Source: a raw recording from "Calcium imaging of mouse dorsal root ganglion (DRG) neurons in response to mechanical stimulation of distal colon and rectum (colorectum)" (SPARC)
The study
The authors keep DRGs (T12 to S1) connected to the colorectum ex vivo in warm Krebs solution, apply mechanical stimuli (distension, mucosal shear) and then chemicals to the gut, and image whole ganglia to characterise colorectal sensory neurons and map where they lie.

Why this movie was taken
It is one recording of many, collected across ganglia, focal layers, animals and stimuli; nobody chose it for what it shows. It films a T12 ganglion of a female mouse (16.7 weeks, saline group). The stimulus, read from the file name, is probably graded colorectal distension (15 to 60 mmHg); onset times are not recorded. VGLUT2 neurons express GCaMP6f (brighter when calcium rises); only a small share of them serve the colon. Widefield, 175 frames over 0 to 34.8 s, about 0.2 s apart (one in 12 kept, so brief events can be missed); scale unknown. Top: fluorescence as deposited, reduced in size. Bottom: same field, aligned, each spot's rise over baseline relative to its surroundings (black none, white 4%), lightly smoothed. It hides whole-field changes; focus shifts, movement or debris can also light it up, and rings or crescents are probably dust.

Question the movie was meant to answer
Do any neurons in this ganglion change calcium during the recording, and if so which, when and for how long?

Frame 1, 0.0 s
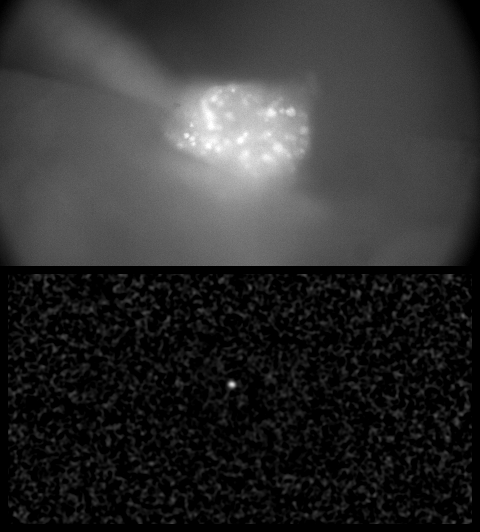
The T12 ganglion holds the cell bodies of sensory neurons, each sending one axon branch to the periphery and another into the spinal cord. It is the compact, bright body here, and the dim band joining one end is probably its nerve or root. In DRG neurons generally, stretch opens mechanically gated channels at endings in the gut wall. The resulting spikes travel along the axon and can invade the soma, where voltage-gated channels admit calcium. GCaMP6f reports that calcium, rising within tens to hundreds of milliseconds and fading over roughly a second or less as pumps clear it, so repeated firing sums into a sustained signal. If colorectal distension is the stimulus, it should recruit only the few neurons that innervate the colon.

Dozens of VGLUT2 somata glow, but resting brightness reflects sensor amount, focal depth and basal calcium, so it does not identify active cells. Just one soma-sized spot, inside the ganglion where a modestly bright cell lies, stands above its own baseline, while the other neurons show no rise above noise. That neuron probably already has raised calcium, from spontaneous firing or a stimulus begun before recording. One frame cannot separate these, nor exclude a focus shift, although a shift would be expected to light up many somata.

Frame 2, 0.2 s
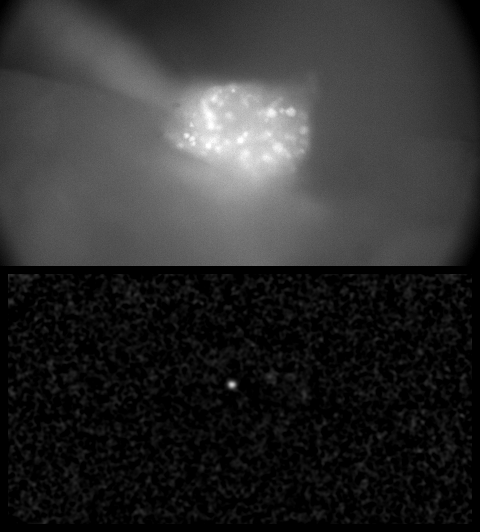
The same single neuron keeps its calcium above baseline, its signal essentially unchanged in size and strength after 0.2 s. Two consecutive frames make a one-frame noise spike unlikely. With GCaMP6f, a single spike's signal would usually have begun to fade by now, so the steady level fits continued firing or slow calcium clearance in this soma, though the interval is too short to tell these apart. Nothing yet ties it to the gut, because the stimulus timing is unknown.

The other neurons remain quiet. Very faint patches now lie over a few bright somata toward the end of the ganglion away from the nerve, but they barely exceed the flicker and sit on the brightest cells, where a slight movement or focus change would show first. I would not count them as responses unless they grow.

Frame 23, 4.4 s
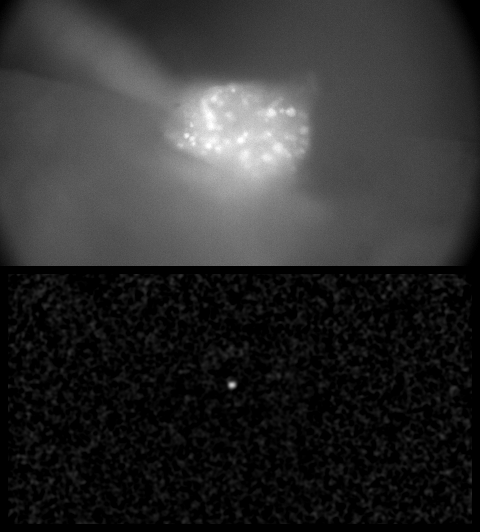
One neuron has kept its calcium above baseline for more than four seconds, while no other soma has joined it. Its signal stays in place at about 4 to 5% above baseline, with little net loss, but it is not flat: it dips near 1.2 s and 3 s and climbs back by about 2.0 s and 3.8 s, and these swings are larger than those at other spots in the ganglion. Recovery after a dip means calcium is being renewed, so this soma is probably firing in irregular bursts rather than only draining an earlier load. In similar ganglia GCaMP6f separates single spikes only up to about 4 Hz (PMC6513768), and most frames are missing here, so individual spikes within a burst could blur together or be lost. A stimulus held since before recording could drive such firing, but so could spontaneous activity, and its onset was not captured. Bleaching or steady defocus alone would not recover in this way.

The faint patches over bright somata away from the nerve weaken toward the flicker and do not grow, so I would not count them as responses. With no other neuron recruited and the ganglion lying almost still until about 4.2 s, nothing before then marks the start of a distension step.

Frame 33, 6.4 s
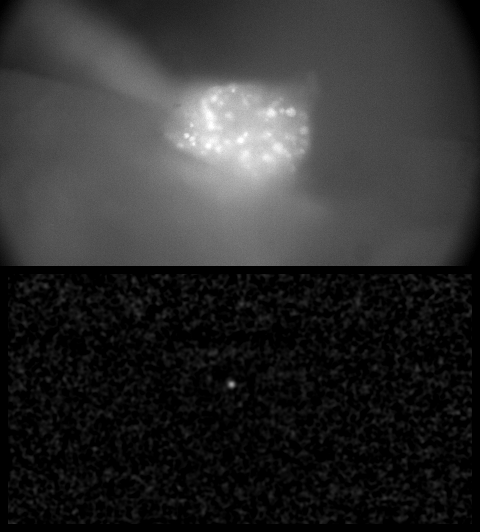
The active neuron's calcium is ebbing: its signal falls from nearly 5% above baseline at about 4.4 s to a little under 4% at 6.4 s, with no clear fresh peak in this interval, yet it is still well above rest. GCaMP6f itself releases calcium faster than this, so the slow fall probably follows the soma's own calcium. Either firing is tapering, as in an adapting ending or a waning spontaneous burst, or it has stopped and a large load is draining. In other sensory neurons a shoulder or plateau on the falling limb reflects mitochondria buffering calcium, but only after loads larger than brief activity gives (PMC3481352).

The gut has probably now been stimulated. Starting at about 4.2 s, the whole ganglion shifts by no more than a few hundredths of a soma's width and then stays displaced. Other recordings of this ganglion shift at nearly the same time, so this probably marks the onset of the stimulus protocol, transmitted through the tissue. The neuron's calcium was raised well before the shift and falls after it, so this onset did not start its activity. No other soma rises above the flicker, so if a first, low-pressure step has begun, it recruits no sustained response in this focal plane.

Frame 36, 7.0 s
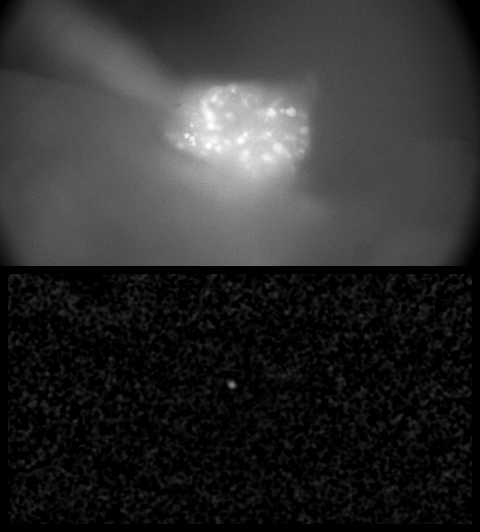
The same neuron's calcium stays raised and is still ebbing slowly: the soma's signal is a little weaker at 7.0 s than at 6.4 s, although a difference this small over 0.6 s is close to frame-to-frame flicker. No fresh rise appears in this short interval, so if the cell is still firing, each new calcium entry is too small or too brief to stand out here. The gradual decline fits either waning discharge or clearance by pumps, perhaps with mitochondria, after firing has stopped. Its position does not change and other somata keep their brightness, so a loss of focus is an unlikely cause.

The ganglion stays in its slightly displaced position, as it would if the gut were being held distended, but no other soma joins in. The active neuron is losing calcium while the presumed step is held, so it is not following the pressure upward; an adapting response would not explain why it was raised before the step.

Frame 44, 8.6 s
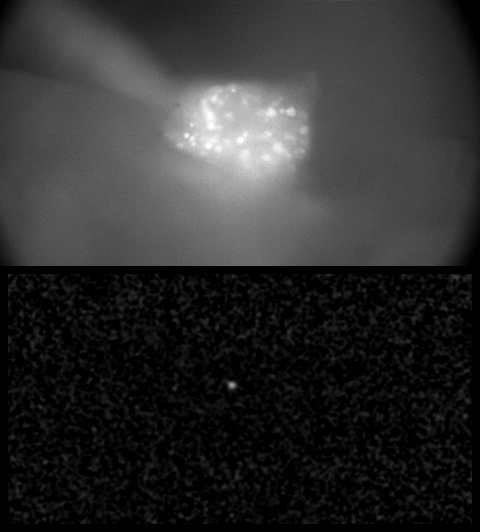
The neuron's calcium sags and then partly recovers: its signal drops to roughly 3% above baseline at 7.2 to 7.6 s, so the dimming at 7.0 s was part of a real small dip, and climbs back to nearly 4% by 8.2 to 8.6 s. This rise is only modestly larger than the flicker, but it resembles the earlier recoveries in the same cell, whereas no other soma shows them. Renewed calcium entry from another short burst of firing would produce such a rebound more readily than simple draining by pumps. Slow mitochondrial release could hold calcium on a plateau after firing stops, but would not easily make it rise again. Spikes themselves are not resolved.

The rest of the ganglion stays quiet, with no second soma above the flicker, while the tissue remains in its displaced position. If this is the first distension step being held, this one neuron's rebound comes several seconds after the step's onset and so is not clearly tied to it.

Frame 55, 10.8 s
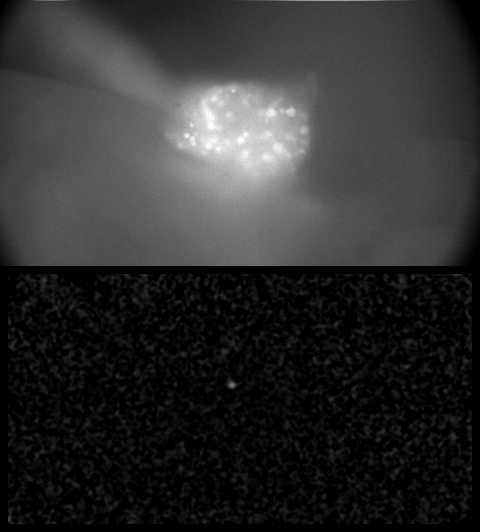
The neuron's calcium holds at about 3.6% above baseline until about 10.2 s and then starts to give way, standing near 3% at 10.8 s. No fresh peak offsets the drop, so calcium removal now outpaces entry, as it would if its bursts were thinning out or mitochondria were releasing less of an earlier load.

Meanwhile the gut has probably been relaxed and distended again. The ganglion moves back at about 9.2 s, about five seconds after it first shifted, and moves out again at about 10.7 s. In similar experiments colorectal pressure is raised in 5 s steps of 15, 30, 45 and 60 mmHg (PMC6513768). A second recording of this ganglion with the same stimulus in its file name makes the same movements about half a second later, whereas its mucosal shear recordings lack this out-and-back pattern. These are therefore probably the end of the first distension step and the start of the second, although no pressure was recorded. The neuron neither fell promptly when the first presumed step ended nor rose as the second began; its decline starts between them. No second soma rises above the flicker, so neither change recruits a sustained response in this focal plane.

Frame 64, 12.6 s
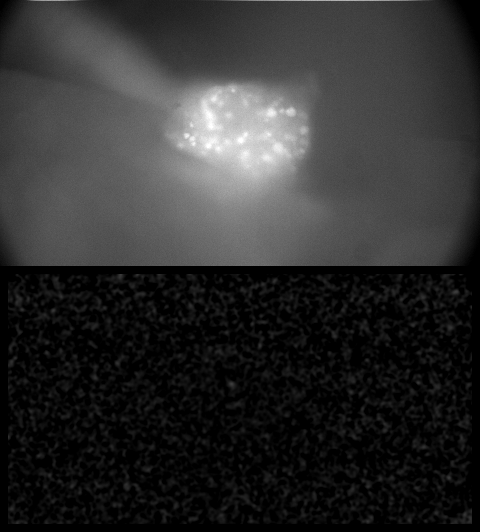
The active neuron's calcium keeps falling, confirming that the drop at 10.8 s was real, but it is still well above baseline. Its signal slides from about 3% to about 2% above baseline by 12.0 to 12.6 s, roughly two-fifths of its starting strength. Between about 10.2 and 12 s it loses calcium faster than in the preceding seconds, so entry or release into the cytosol has probably become weaker while pumps and exchangers keep removing it. Fewer spikes would do this, with GCaMP6f's own decay adding little delay. So would mitochondria giving up less stored calcium. What remains shows that the cell is not yet back at rest.

The quickening argues against steady bleaching, and the spot keeps its place and shape, which argues against defocus or sideways movement. The ganglion meanwhile stays shifted, as if the second distension step were being held. A neuron encoding that pressure would be expected to gain calcium now; this one loses it, which makes this step an unlikely driver. No other soma changes with it.

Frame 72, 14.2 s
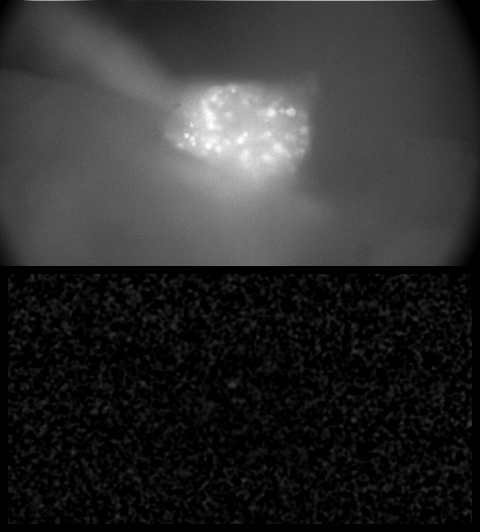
The active neuron's calcium has stopped falling for the moment and wavers around 2% above baseline, so some calcium must still be entering its cytosol or being released into it. Its signal is weak near 13.2 s, somewhat stronger at 13.4 to 13.8 s, and weak again at 14.2 s. That small rise is near the limit of detection and I would not count it alone as a new transient, but it stays on the same soma and repeats the dips and recoveries seen earlier.

Occasional spikes or short bursts at a lower rate than before would sustain such a wavering level. Pumps and exchangers also work more slowly as calcium nears rest, and mitochondria may still leak a little, but clearance alone would not bring the signal back up.

No other soma rises above the flicker, although the ganglion remains displaced as if the second distension step were still being held. The presumed step therefore shows no sustained recruitment in this focal plane.

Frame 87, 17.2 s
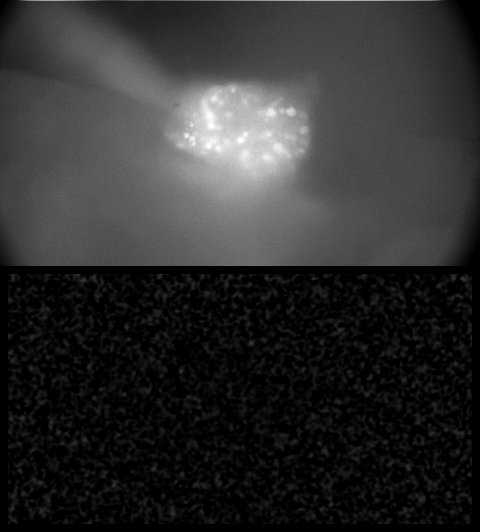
The active neuron loses most of its remaining calcium in this interval. After one more small recovery at about 15.0 s, its signal falls from about 2% to under 1% above baseline by 16.2 s, where it stays to 17.2 s, too faint to stand out in any single frame but still above zero on average. A recovery followed by a fall within about a second fits a last short burst of firing and its clearance by pumps, and the low remainder is the expected tail, when removal slows near rest and mitochondria may still leak.

At about 15.8 s the ganglion moves back, roughly five seconds after its previous outward shift, so the second distension step probably ends here, and it begins to move out again at about 17.2 s. The neuron starts to fall at about 15.2 s, slightly before this, so the coincidence could suggest a link, but its calcium had already been falling during the held step. The end of a spontaneous burst looks at least as likely. The tissue shift cannot itself explain the loss, because other somata do not change with it. No other soma rises above the flicker.

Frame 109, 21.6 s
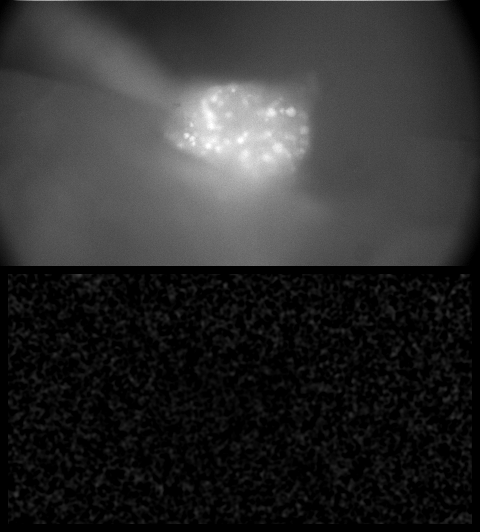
The active neuron completes its slow return toward rest: its average signal slides from about 0.8% above baseline at 17.2 to 18 s to about 0.3% by 20 to 21.6 s, which is no more than quiet spots in the ganglion vary. The tail is too faint to see in single frames and is detectable only until about 19 s. It shows no further recovery, so the bursts have probably stopped and pumps are clearing the last excess calcium, with any mitochondrial leak running out. Isolated spikes could still be hidden.

The ganglion stays shifted throughout, as if a third distension step were being held. In similar experiments the third pressure is 45 mmHg, well into the noxious range for mouse colorectum (PMC6513768). Neither this neuron nor any other answers with a sustained rise, as expected if few or none of the cells in this focal plane serve the colon. Many thoracolumbar colonic afferents have high thresholds and adapt quickly (PMC6288476), so a brief discharge could have fallen between the sampled frames. The bright somata remain bright without changing, which again shows that resting fluorescence does not mark activity.

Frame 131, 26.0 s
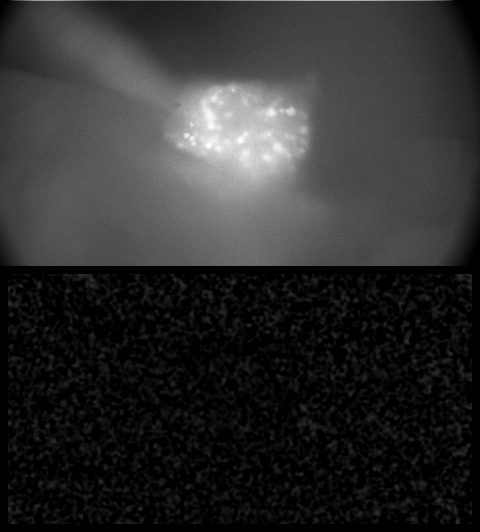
The ganglion's neurons stay at rest from 21.6 to 26.0 s: no soma shows a lasting rise above the flicker, and the neuron that was active earlier no longer differs from baseline. It has been without detectable calcium signal for about seven seconds, so its calcium probably sits at its resting set point, where pumps and exchangers match a small leak. A faint patch near the ganglion's edge away from the nerve at 26.0 s, and a one-frame glint at the edge at 24.6 s, are no stronger or longer than flicker and movement there can produce, so I would not call them responses.

The gut has probably passed into its last and strongest distension step. The ganglion moves back at about 22.3 s and out again at about 23.6 s, repeating the timing of the earlier cycles. The earlier neuron does not answer this presumed step even though it had been active before the first one. A neuron driven by distension would be expected to respond most to the highest pressures, so its early activity was more probably spontaneous or driven from another target. Brief, single-spike responses could still be missed.

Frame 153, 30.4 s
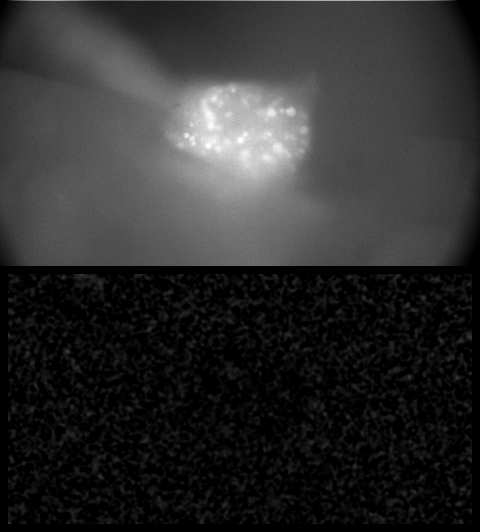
The ganglion's neurons stay at rest from 26.0 to 30.4 s: no soma holds a rise that looks like a calcium response, and the one active earlier has now been silent for about 11 s. Ongoing repetitive firing in it is therefore unlikely, and its calcium probably sits at a set point where pumps balance a small leak.

The ganglion remains shifted until about 28.7 s and then moves back, about five seconds after the last outward shift, so the fourth distension step probably ends here. Neither its holding nor its release recruits a sustained response in this focal plane. Faint changes come and go near the ganglion's edge away from the nerve, but brightening on one side of a bright soma is paired with dimming on the other, as slight movement produces, so I would not call them calcium responses. This fits a plane with few or no colonic afferents, or afferents whose discharge was too brief to be caught.

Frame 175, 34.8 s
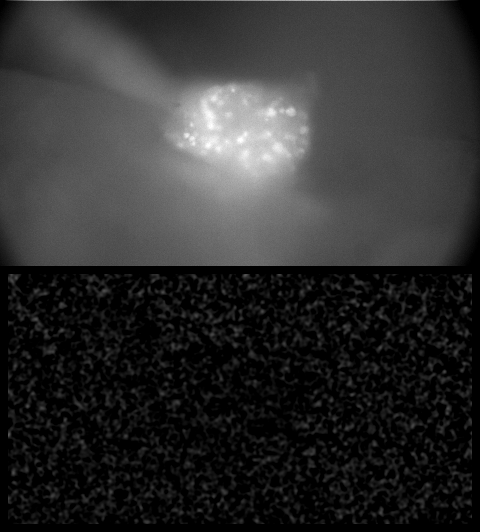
The ganglion ends the recording at rest: from 30.4 to 34.8 s no soma rises above the flicker, and the neuron active at the start has been silent for about 15 s. The flicker is stronger at 34.8 s, but across the whole field, including outside the ganglion, so it is noise (probably less smoothing at the last frame) and not calcium entering neurons. The tissue no longer makes stepwise shifts, consistent with the distension protocol being over.

Over the whole movie, one VGLUT2 neuron showed raised calcium, from before the first frame until about 16 s with a faint tail to about 19 s, and it did not visibly become active again. Its small recoveries during the decline make waning bursts of firing, followed by clearance, the likeliest account. The ganglion's movements suggest four distension steps of about five seconds, between about 4 and 29 s. If so, this neuron was active before the first step, fell through the second and was silent in the last two, so distension probably did not drive it. No other neuron gave a sustained response, and brief ones may have been missed.

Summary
In DRG sensory neurons generally, stimulation of peripheral endings generates spikes that can invade the soma, where voltage-gated channels admit calcium. GCaMP6f reports the balance between that entry and removal by pumps, exchangers and mitochondria.

In this T12 ganglion, dozens of VGLUT2 somata glow at rest, but only one, a modestly bright cell inside the ganglion, was clearly above its own baseline. Its signal was already about 5% up at 0.0 s, wavered with small recoveries (clearest at 3.8 s), was near 3.6% until 10.2 s, and fell to about 2% by 12 s. It wavered there until 15 s, dropped under 1% by 16.2 s, and left a tail detectable until about 19 s.

The recoveries favour irregular bursts of firing that thinned out and stopped, with mitochondria perhaps prolonging the plateau. The spot kept its place and shape and no other soma changed with it, so movement or defocus is unlikely.

The whole ganglion shifted slightly and returned four times, at about 4.2 to 9.2, 10.7 to 15.8, 17.2 to 22.3 and 23.6 to 28.7 s. These were probably the four 5 s pressure steps used in similar experiments (PMC6513768), since another distension recording of this ganglion shows the same pattern and its shear recordings do not. No neuron gave a sustained rise with any of them.

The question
Mostly answered. One neuron probably changed its calcium: it was raised from before recording until about 16 s, with a tail to about 19 s, and was at baseline from then to 34.8 s. The recorded duration is a minimum, because its onset was missed. No other soma rose durably; the faint changes near the ganglion's edge away from the nerve are paired brightening and dimming, as slight movement gives.

Distension probably did not drive this neuron. It was active before the first inferred step, fell during the second and was silent during the last two, presumably strongest, ones. In a shear recording of the same focal layer it stayed flat, while another soma rose by about 3% and faded over several seconds. The step times are inferred from movement, not from recorded pressure. Brief responses between sampled frames, cells outside the focal plane and changes shared by the whole field could have been missed.

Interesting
1. The neuron's calcium fell in stages with small recoveries: plateau, drop from about 10.2 to 12 s, second plateau, drop from about 15.2 to 16.2 s, then a tail. I am fairly sure of the shape; that it reflects thinning bursts rather than mitochondrial release is likely but unproven. Test: record spikes from its axon during imaging, and block mitochondrial calcium uptake or release.

2. The tissue's own movement seems to report the stimulus, and the active neuron ignored it. I am fairly sure of the four movements, moderately sure that they are distension steps. The cell may serve another target or fire spontaneously. Test: log pressure with imaging, and label colonic neurons by retrograde tracing.

3. The active neuron was not among the brightest at rest, while bright somata stayed quiet. Resting brightness may reflect sensor amount or depth more than excitability. I am sure of the mismatch, but one cell shows no trend. Test: compare resting fluorescence with responses to depolarising potassium, using a calcium-insensitive reference fluorophore.

